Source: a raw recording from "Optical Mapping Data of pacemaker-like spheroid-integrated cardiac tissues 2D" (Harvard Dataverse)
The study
Engineered tissues of neonatal rat ventricular cardiomyocytes (the sink) are joined to pacemaker-like spheroids (the source) and imaged by calcium optical mapping. The collection has 2D tissues with different source/sink pairings and two 3D samples, each recorded four times in succession.

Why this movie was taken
It is recording 2 of 4 of 3D sample S4_20u, begun about 41 s after the first, so it is a repeat of one tissue and not a separate condition. Genetic modification, treatment and the meaning of '20u' are unknown. The tissue is a rectangular frame with three openings and a neck and tab at right; that the spheroid sits there is inferred. Left: raw fluorescence, gamma 0.8. Right: dF/F of the same field, black 0 to white 0.22, brighter when calcium is higher; indicator unknown. 400 frames, 10 ms apart, each averaging 2 camera frames, cover 15 to 19 s of a 30 s recording at 200 Hz. Scale unknown. No stimulus is recorded; inferred unpaced. dF/F is smoothed and uses a running 3 s 10th-percentile baseline. There is no motion correction, so movement can alter dF/F at edges; glow outside the tissue is probably scattered light. The excerpt was not chosen for its content.

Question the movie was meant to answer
Does calcium change in the frame, neck or tab during these 4 s, and if so where, when and in what spatial order?

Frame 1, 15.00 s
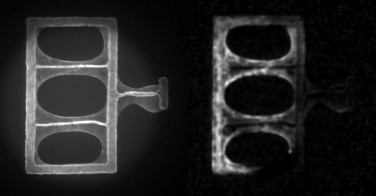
Neonatal rat ventricular myocytes make up this frame. Each one normally fires when current arriving through gap junctions depolarises it: L-type channels open, ryanodine receptors release stored calcium, the myofilaments contract, and SERCA and the sodium-calcium exchanger then clear the calcium. The neck and tab probably hold the pacemaker-like spheroid, a small source that would have to supply enough current through the narrow neck to excite the much larger ventricular sink. The recording asks whether calcium rises in each part, and in what order, with no recorded stimulus.

The tissue is already partway through a calcium transient. Calcium is raised along the strut farthest from the neck and around the rims of the openings, but is much lower in the outer part of the neck-side strut and near baseline in the corner below the neck. Neighbouring regions are therefore at different phases, as in a travelling wave, though one frame cannot tell whether the low regions are waiting to fire or have already recovered. The neck and tab show only faint outlines, which could come from movement, so the source has no clear transient at this instant. The dense ridges along the crossbars also show little fractional change, perhaps because their high resting fluorescence dilutes it.

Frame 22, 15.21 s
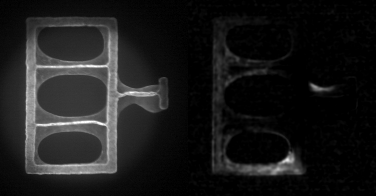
The corner below the neck had not recovered but was waiting to fire, which settles the question left open in the first note. Calcium advances along the outer strut beneath the third opening, reaches the inner side of this corner by about 15.12 s and its outer edge by about 15.20 s. Meanwhile the rest of the frame is relaxing, presumably as SERCA and the sodium-calcium exchanger clear calcium. The neck-side strut reaches baseline first and the far strut keeps a residue, which fits earlier activation near the neck. The corner is therefore excited late, from the far side; why the direct route down the neck-side strut did not reach it first is not visible here.

Separately, a new calcium rise appears partway along the neck's upper side at about 15.15 s, clear of the frame junction. It spreads mainly toward the frame and is strong and brightest there by 15.21 s. Raw fluorescence in this patch climbs by about a sixth while the tissue hardly shifts, so movement does not explain it. The neck-side strut between it and the corner is dark, so the neck probably fires on its own, although an unseen path cannot be excluded. The tab shows no clear transient, and the neck's activity has not yet entered the frame.

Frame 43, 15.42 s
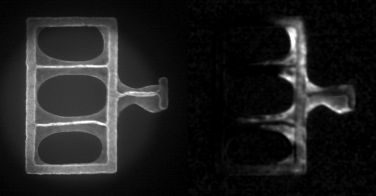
The neck's activity now captures most of the frame. From its start partway along the neck's upper side, calcium fills the shoulder at the frame junction by about 15.24 s, crosses the dense ridge to the neck's other half by about 15.27 s and reaches the tab by 15.29–15.32 s. The visible origin is therefore within the neck, not the tab where the spheroid was inferred to sit. The adjoining strut responds only from about 15.28 s, roughly 0.13 s after the neck's first rise, a lag that fits a small source slowly charging a larger ventricular load, though slow local conduction could also cause it.

The wave then runs up the neck-side strut to its far corner by about 15.4 s and enters both crossbars. Meanwhile the earlier wave climbs out of the late corner along the outer strip of the lower strut. The two meet beside the lower crossbar at about 15.35–15.37 s, where they probably collide and stop on refractory tissue. Below that meeting point it is the earlier wave, not the neck's, that turns inward from about 15.34 s and lights the third opening's neck-side rim. The new beat therefore does not reach the corner by the short route, because the last beat has just excited it. The far strut has relaxed to near baseline, presumably ready to be re-excited.

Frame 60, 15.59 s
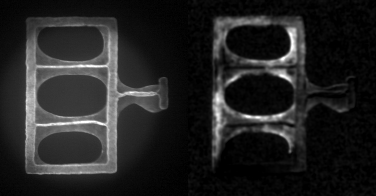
The neck's wave now crosses the frame by three parallel routes and re-excites the far strut, confirming that this strut had recovered. The lower crossbar conducts first, its calcium rise reaching the far end by about 15.45–15.48 s. The upper crossbar and the upper strut follow by about 15.50–15.56 s. The outer far strut at the lower crossbar brightens only at about 15.53 s. This pause probably arises because a thin bridge must charge a larger mass of coupled myocytes.

Activity then spreads both ways along the far strut. By 15.59 s it has nearly reached the front descending from the upper corner, with a last dark gap near the upper crossbar, while its other end heads toward the lower strut, still dark. The neck and tab are back near baseline, leaving only faint outlines.

This path could lead back to the late-firing corner, so circulating re-entry remains a rival to independent neck firing; the spatial order of the next neck rise should help discriminate.

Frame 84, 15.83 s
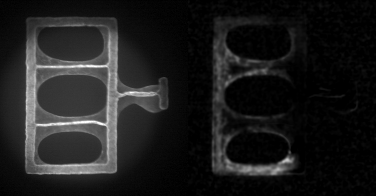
The wave that began in the neck completes its path around the frame and re-excites the late-firing corner below the neck. Calcium turns from the far strut into the outer strut beneath the third opening at about 15.63 s, passes its middle by roughly 15.71–15.75 s, and reaches the corner at 15.79–15.83 s, where the rise is now strongest. The corner last fired near 15.14 s, so its cycle is about 0.68 s.

Meanwhile activity along the neck-side rim of the third opening stays stalled at one small spot and never reaches the corner. This activity came from the earlier wave that had climbed out of the same corner, so it was running back toward tissue that had fired less than 0.4 s before it arrived. Those cells were probably still refractory, or the strut conducts poorly there. Block in one direction with a long return path is what re-entry requires.

Elsewhere calcium is falling, neck side first, so those myocytes are recovering excitability. The neck and tab show thin edge lines, likely movement, and a barely visible streak on the neck's upper side. A neck pacemaker would drive the corner at a fixed delay, so the timing of the next neck rise cannot by itself separate it from re-entry; where that rise starts can.

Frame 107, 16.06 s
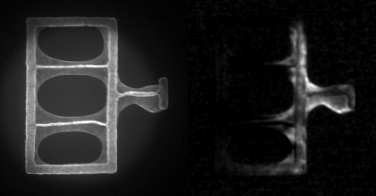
The neck fires again on schedule, and the spatial order favours a local source there over re-entry. Calcium strengthens from about 15.84 s at the same place partway along the neck's upper side, about 0.68 s after its last rise (roughly 1.5 Hz). It fills the shoulder at the frame junction by about 15.92 s, spreads to the neck's other half by 15.95 s and reaches the tab by about 15.98 s. The strut between corner and neck is still dark when the neck starts. The corner's wave only begins climbing clearly at about 15.94–15.98 s, too late to have triggered it, unless it used a path invisible in calcium.

The adjoining strut again lags the first rise, by about 0.13 s, consistent with a small source charging a larger load. By about 16.02–16.05 s the neck and corner waves join beside the lower crossbar and probably annihilate, and the corner wave turns into the third opening's neck-side rim. The neck wave now climbs toward the upper corner and enters both crossbars, farther along the lower one, while the recovered far strut awaits it.

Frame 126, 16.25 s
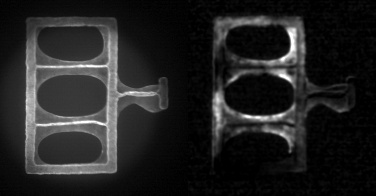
The frame follows the neck's second beat one-to-one, repeating the earlier route about 0.68 s later. The lower crossbar again leads, reaching its far end by 16.12–16.16 s, with the upper crossbar and upper strut following by 16.19–16.22 s. The outer far strut again responds only after a pause, at about 16.19–16.22 s, then conducts both ways while another front descends from the upper corner. A delay recurring at the same junction supports a fixed source-load mismatch there, though slow coupling could do the same.

Within the upper crossbar, the edge along the first opening conducts ahead of the middle-opening edge, so the two sides are probably poorly coupled across the dense ridge near the neck.

The third opening's neck-side rim, lit by the wave that climbed from the late corner, conducts back toward that corner and stalls again beside it while it is still recovering from its beat at about 15.8 s. Probably each late corner beat leaves the lower strut refractory, so the next neck wave is stopped at the lower crossbar and the corner again fires late. The neck and tab have relaxed.

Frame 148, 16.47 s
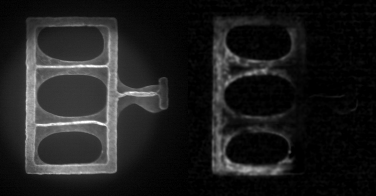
The second neck-driven beat finishes its circuit of the frame on the same timetable, about 0.68 s after the first. By 16.29 s calcium has filled the gap in the far strut near the upper crossbar and, along the middle opening, the gap in that crossbar between activity on its two sides. Fronts probably meet and cancel there, each running into refractory tissue. The only visibly advancing front then turns into the outer strut beneath the third opening at about 16.32 s and reaches the rim beside the late corner by 16.47 s.

The activity on the third opening's neck-side rim stays stalled at one point until the long-way wave arrives just beyond it. Those cells could therefore fire, but the stalled front never excited them. Refractoriness remains plausible, but stopping at a small bright spot in the raw image suggests a fixed structural or coupling defect may contribute.

Elsewhere calcium falls, neck side first. The neck is quiet; at its earlier interval it should fire near 16.52 s.

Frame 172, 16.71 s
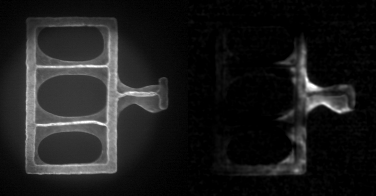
The neck fires a third time at the predicted moment, supporting a regular pacemaker there. Calcium begins rising at about 16.52 s, 0.68 s after the last rise. It starts partway along the neck's upper side, clear of the frame junction, and extends inward to the shoulder by 16.59 s. This places the visible origin within the neck and weakens frame-to-neck re-entry, especially as the late wave is only then filling the corner and the strut between them is dark. A calcium-silent path remains possible.

From the shoulder, the neck's lower half responds by 16.63 s and the tab by 16.67 s, so the tab again follows rather than leads. The adjoining strut is faint by 16.64 s and clear by 16.67 s, repeating the source-to-sink delay of about 0.13–0.15 s.

The corner wave climbs from about 16.63 s and joins the neck wave beside the lower crossbar by 16.71 s, where they probably annihilate. The neck wave is now entering both crossbars, while the far strut has relaxed, presumably regaining excitability.

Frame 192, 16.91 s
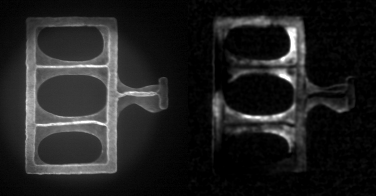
The frame follows the neck's third beat one-to-one, on nearly the same timetable 0.69 s later. The lower crossbar reaches its far end by about 16.81 s, but the adjoining outer far strut brightens only at 16.88–16.91 s, so the junction delay recurs. The upper strut's wave reaches the far upper corner in that same window.

Within the crossbars, calcium first advances as a thin streak beside the dense ridge, then widens toward the opening. Myocytes there are probably aligned lengthwise and conduct faster along the bar than across it. In the upper crossbar, the middle-opening rim stalls near the neck side from 16.78 to 16.84 s, then most of its length rises almost together by 16.88 s. This suggests excitation crosses the ridge from the first-opening side, so the two sides are coupled, only with delay.

Activity again stops on the third opening's neck-side rim, while the corner, neck and tab relax.

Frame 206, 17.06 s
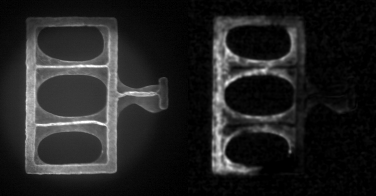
The third neck-driven beat re-excites the recovered far strut within about 0.07 s, then heads for the late corner. Calcium fills the strut in both directions from the lower crossbar; near the upper crossbar it closes the gap to the descending front by 16.96–16.98 s, where the two probably cancel. Toward the third opening, the outer strip leads the opening's rim at 16.96 s, again suggesting faster conduction along a strut than across it.

The surviving front turns the corner by about 16.98 s and is roughly halfway along the outer strut by 17.06 s. It advances more slowly there, perhaps because the turn weakens its current supply or because coupling is poorer.

In the upper crossbar, a bright link spans the dense ridge near mid-length from 16.96 s, a possible bridge between its two sides, though it appears too late to prove that excitation crossed there. The stalled rim tip beside the third opening stays at its small raw-bright spot while the neck relaxes.

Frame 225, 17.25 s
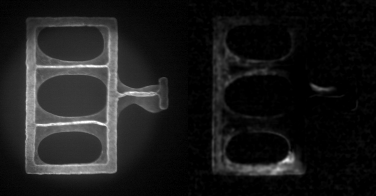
The neck fires a fourth time, holding its roughly 0.7 s rhythm and pointing to a pacemaker inside the neck. Calcium first appears at about 17.20 s as a small streak on the neck's upper side, clearly outside the frame junction, and by 17.25 s it reaches back toward the shoulder and outward along the neck. The adjoining frame strut is dark and the tab shows no clear transient, so neither visibly triggers it. The thin line along the neck ridge beforehand is probably movement.

Meanwhile the previous beat's wave completes its route beneath the third opening. It reaches the rim beside the stalled spot by 17.15 s, then brightens the inner corner by 17.19 s and spreads slowly outward. That corner is still filling when the neck fires, again arguing against corner-to-neck re-entry. Elsewhere calcium falls, the neck-side strut clearing first, presumably leaving it ready for the coming beat.

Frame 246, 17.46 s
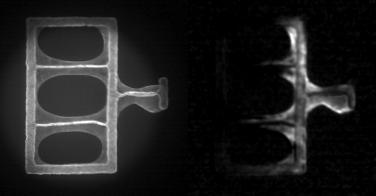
The fourth neck beat captures the frame again, about 0.68 s after the third. From its start on the neck's upper side, calcium builds toward the shoulder by 17.29 s. It then appears across the dense ridge, along much of the lower half's length, by 17.32 s, while the frame strut is still dark. The lower half is therefore excited within the neck rather than by a detour through the frame. The tab follows, faintly at 17.35 s and clearly by 17.39 s.

The shoulder stays bright for about 0.06 s before the strut responds at 17.35 s; the wave then covers the upper half of that strut, a far longer path, in roughly 0.1 s. The delay thus has two parts, about 0.09 s of spread and build-up inside the neck and 0.06 s at the junction. The second part is expected if the neck must charge a larger load, though poor coupling there would look similar.

The late corner's wave climbs only from about 17.32 s, after the neck fired, and joins the neck wave beside the lower crossbar by 17.43 s, probably annihilating. The lower crossbar leads again, while the far strut has relaxed.

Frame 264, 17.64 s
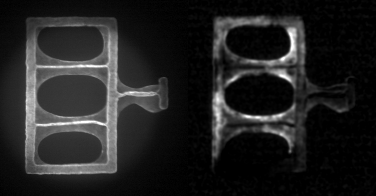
The frame follows the neck's fourth beat one-to-one, about 0.68 s after the third, with the same delays in the same places. The lower crossbar conducts to its far end by 17.49–17.52 s, yet the outer far strut brightens only from about 17.58 s and clearly by 17.61 s. By 17.64 s calcium has spread both ways along it, nearly meeting the front descending from the upper corner.

The upper crossbar gives stronger evidence for crossing its dense ridge. Until 17.51 s its first-opening side is active well beyond mid-length while the middle-opening rim is still stalled near the neck. As the first-opening side reaches the far end at about 17.53 s, a faint rise appears almost at once beside the ridge on the stalled side, along the half farther from the neck, and widens to the rim between 17.55 and 17.61 s. Excitation probably crosses there with little delay, within about 0.01 s, whereas nearer the neck the same sides differ by about 0.1 s. Coupling across the ridge therefore seems uneven along its length; the mid-length bridge again appears late.

The rim beside the third opening stops at its usual spot by 17.61 s, with the corner still relaxing. The neck and tab have recovered.

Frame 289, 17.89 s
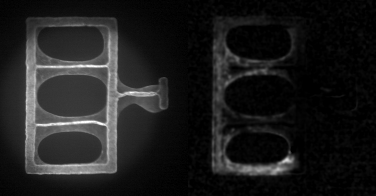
The fourth beat's wave is finishing its circuit, and the inner side of the late corner is now firing. Calcium turns from the far strut into the strut beneath the third opening by 17.68 s, is about halfway along by 17.77 s and reaches the rim beside the stalled spot by 17.85 s. Each step falls about 0.68–0.69 s after the third beat's, so this route conducts one-to-one with a stable delay.

The stalled rim activity again waits at its spot for over 0.15 s without exciting the quiet tissue just beyond, which then fires from the other side. A fixed coupling or structural defect there, perhaps with lingering refractoriness, fits this repeated block.

Elsewhere calcium declines, neck side first and far strut later, following activation order as clearance proceeds. At 17.89 s a small streak reappears on the neck's upper side, where the fourth beat began, about 0.69 s after that onset. It is probably the fifth beat starting, but it is still faint, and the thin line along the ridge may be movement.

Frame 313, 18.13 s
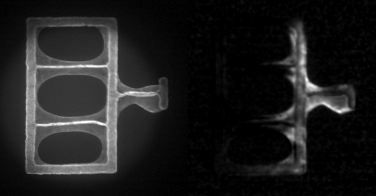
The neck fires a fifth time, so the faint streak at 17.89 s was the start of a beat and not just movement. Calcium strengthens along the neck's upper side by 17.93 s, fills the shoulder by 17.97 s, then rises in the lower half by 18.01 s and clearly in the tab by 18.05 s. The onset comes about 0.69 s after the fourth, again favouring a steady pacemaker in the neck. The adjoining strut responds only around 18.05 s, about 0.15 s after the streak, again including the build-up within the neck.

The fourth beat's wave fills the outer corner by 17.97 s and climbs from about 18.01 s, roughly 0.8 s after its own onset. A beat thus needs longer to cross the tissue than the pacemaker's interval, so two beats coexist. By 18.09 s the fronts have joined beside the lower crossbar, probably annihilating, and the older wave has turned into the third opening's neck-side rim. The new beat therefore finds the lower strut freshly refractory, which probably keeps the corner late, while the far strut has recovered.

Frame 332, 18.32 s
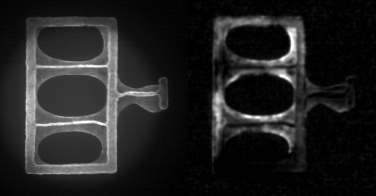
The frame follows the neck's fifth beat one-to-one, about 0.69 s after the fourth, so the coupling has held for every beat the movie shows from the start. The lower crossbar again leads, reaching its far end by 18.19–18.23 s. The outer far strut is faint at 18.26 s and clearly active by 18.29 s, repeating the delay at that junction. By 18.32 s calcium spreads both ways along the strut, leaving only a gap near the upper crossbar before it meets the front from the upper corner.

In the upper crossbar, the middle-opening rim stays stalled at a bright tip from about 18.16 to 18.20 s. At 18.21–18.22 s a faint band appears beside the ridge, nearly together with activity reaching the far part of the opposite side, and widens to the rim by 18.29 s. No mid-length bridge stands out beforehand, further favouring a quick sideways crossing along the half of the ridge farther from the neck.

The neck relaxes while the first-opening rim beside the neck-side strut stays strongly raised; its transient is larger than its neighbours' but lasts no longer, about 0.25 s at half height, so slower clearance is unlikely. The third opening's rim stops at its usual spot.

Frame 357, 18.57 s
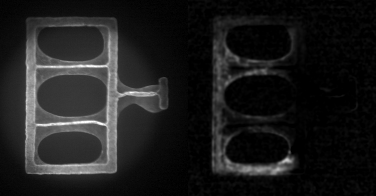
The fifth beat's wave completes the far half of its circuit on a stable timetable, and the late corner begins firing again. Calcium closes the gap in the far strut by 18.36 s, turns beneath the third opening by 18.40 s, is about halfway along by 18.45 s and reaches the rim beside the stalled spot by 18.53 s. By 18.57 s the corner's inner side is strongly raised while its outer edge is still dark, about 0.68 s after the previous beat. The stalled rim tip again persists for over 0.15 s without exciting the tissue beyond it, repeating the local block.

Elsewhere calcium falls, neck side first. The first-opening rim beside the neck-side strut drops nearly to baseline ahead of the far strut, in keeping with its earlier activation and a large transient of ordinary length.

A faint streak on the neck's upper side at 18.57 s fits the pacemaker's expected sixth onset, though movement remains possible until it strengthens.

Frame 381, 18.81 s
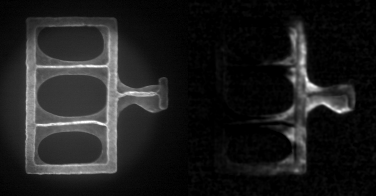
The neck fires a sixth time, confirming the faint streak at 18.57 s as a true onset. The six onsets average about 0.68 s apart (near 1.5 Hz), as expected of a steady pacemaker. By 18.61 s calcium extends both ways along the neck's upper side, then strengthens most toward the shoulder. The lower half follows by 18.69 s and the tab clearly by 18.73 s, so the tab again follows, although a spheroid with weak calcium signal could still pace the neck unseen.

The adjoining strut responds by 18.73 s, again about 0.15 s after the streak. Its wave then nearly reaches the upper corner by 18.81 s, so the slow step is build-up in the neck and charging of the junction, not conduction along the strut.

The fifth beat's wave fills the outer corner by 18.65 s, starts climbing by 18.69 s and meets the new beat near the lower crossbar by 18.77 s, where both probably end. The lower crossbar again leads, while the far strut has relaxed, presumably ready to be re-excited.

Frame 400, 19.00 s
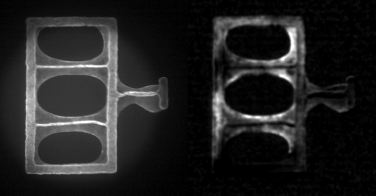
The frame follows the neck's sixth beat, about 0.68 s after the fifth, so excitation reaches the far strut on the same route to the end. The lower crossbar is active to its far end by 18.87–18.91 s, while the outer far strut is only faint at 18.94 s and clear at 18.97 s. By 19.00 s calcium spreads both ways along it, not quite meeting the front descending from the upper corner.

In the upper crossbar, the middle-opening rim again waits near the neck until a band appears beside the ridge at about 18.90 s and widens to the rim, repeating the probable sideways crossing. The third opening's rim, lit again by the previous beat's wave climbing from the corner, stops at its usual spot with the corner relaxing; the corner's response to this beat falls after the movie.

Overall, calcium rises first on the neck's upper side, then in the tab and neck-side strut, crossbars, far strut and, on earlier beats, the late corner. This supports a neck pacemaker, but calcium alone cannot identify its cells or exclude a silent electrical path.

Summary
Gap-junction-coupled ventricular myocytes conduct each beat through this frame, and calcium rises as each region is excited, then falls as SERCA and the sodium-calcium exchanger presumably clear it. The movie opens mid-beat at 15.00 s. Six neck beats follow, first visible near 15.15, 15.84, 16.52, 17.20, 17.89 and 18.57 s, about 0.68 s apart (1.5 Hz).

Each beat starts partway along the neck's upper side, fills the shoulder in about 0.09 s, reaches the tab, and enters the neck-side strut after about 0.13–0.15 s. It then crosses the frame, with the lower crossbar leading, and re-excites the far strut about 0.4 s after onset. The wave returns beneath the third opening to the neck-side corner, which fires 0.6–0.75 s after onset. From there it climbs the neck-side strut and meets the next beat beside the lower crossbar, where both probably annihilate. Beats therefore overlap, and each old wave leaves the lower strut refractory, which probably keeps the next beat off the short route and the corner late. The far strut follows all six beats; the sixth beat's corner response falls after the movie ends.

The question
Calcium clearly changes in the frame, neck and tab, repeatedly and in a reproducible order. It rises first on the neck's upper side, toward the first opening (faint at 17.89 s), then in the shoulder and lower half of the neck, then in the tab and neck-side strut at similar times (16.06 s). Crossbars, far strut (19.00 s) and late corner (17.89 s) follow. The near-identical patterns at 15.00 and 17.06 s, three cycles apart, show its regularity.

The movie answers where, when and in what order clearly, but the driver only partly. A neck pacemaker fits best. Across the four recordings of this tissue the beat interval shortens from about 0.69 to 0.66 s while the neck-to-corner delay stays near 0.60–0.62 s, so travel around the frame does not seem to set the rhythm. A calcium-silent spheroid or electrical path remains possible. Movement is too small to explain the neck transients but may draw the thin edge lines. In other work, TBX18-reprogrammed spheroids conduct slowly and can drive a rat myocyte sheet (PMC6864514); whether this tissue carries such cells is unknown.

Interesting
First, the old wave climbing from the corner, not the new neck beat, turns into the third opening's neck-side rim and runs back toward the corner. It stops at one small raw-bright spot in each beat, while tissue beyond fires later from the other side. Refractoriness after the corner's own beat, less than 0.4 s earlier, or a structural or coupling defect could cause this, and either could favour re-entry. I am confident of the block, unsure of its cause. Slower pacing, pacing from the corner, and connexin-43 staining would test it.

Second, excitation pauses where the neck meets the frame and where the lower crossbar meets the far strut. Source-load mismatch is likely, but poor coupling could look similar. Voltage mapping, altered junction widths and partial gap-junction block would help separate them.

Third, the upper crossbar's middle-opening rim waits near the neck until activity on the first-opening side reaches the far half. A band then appears beside the dense ridge within about 0.01 s and spreads to the rim. Coupling across the ridge may be good in the far half and poor near the neck, where the lag is about 0.1 s; I am moderately confident. Fibre-alignment and connexin imaging, faster voltage mapping, and cutting the ridge would test it.

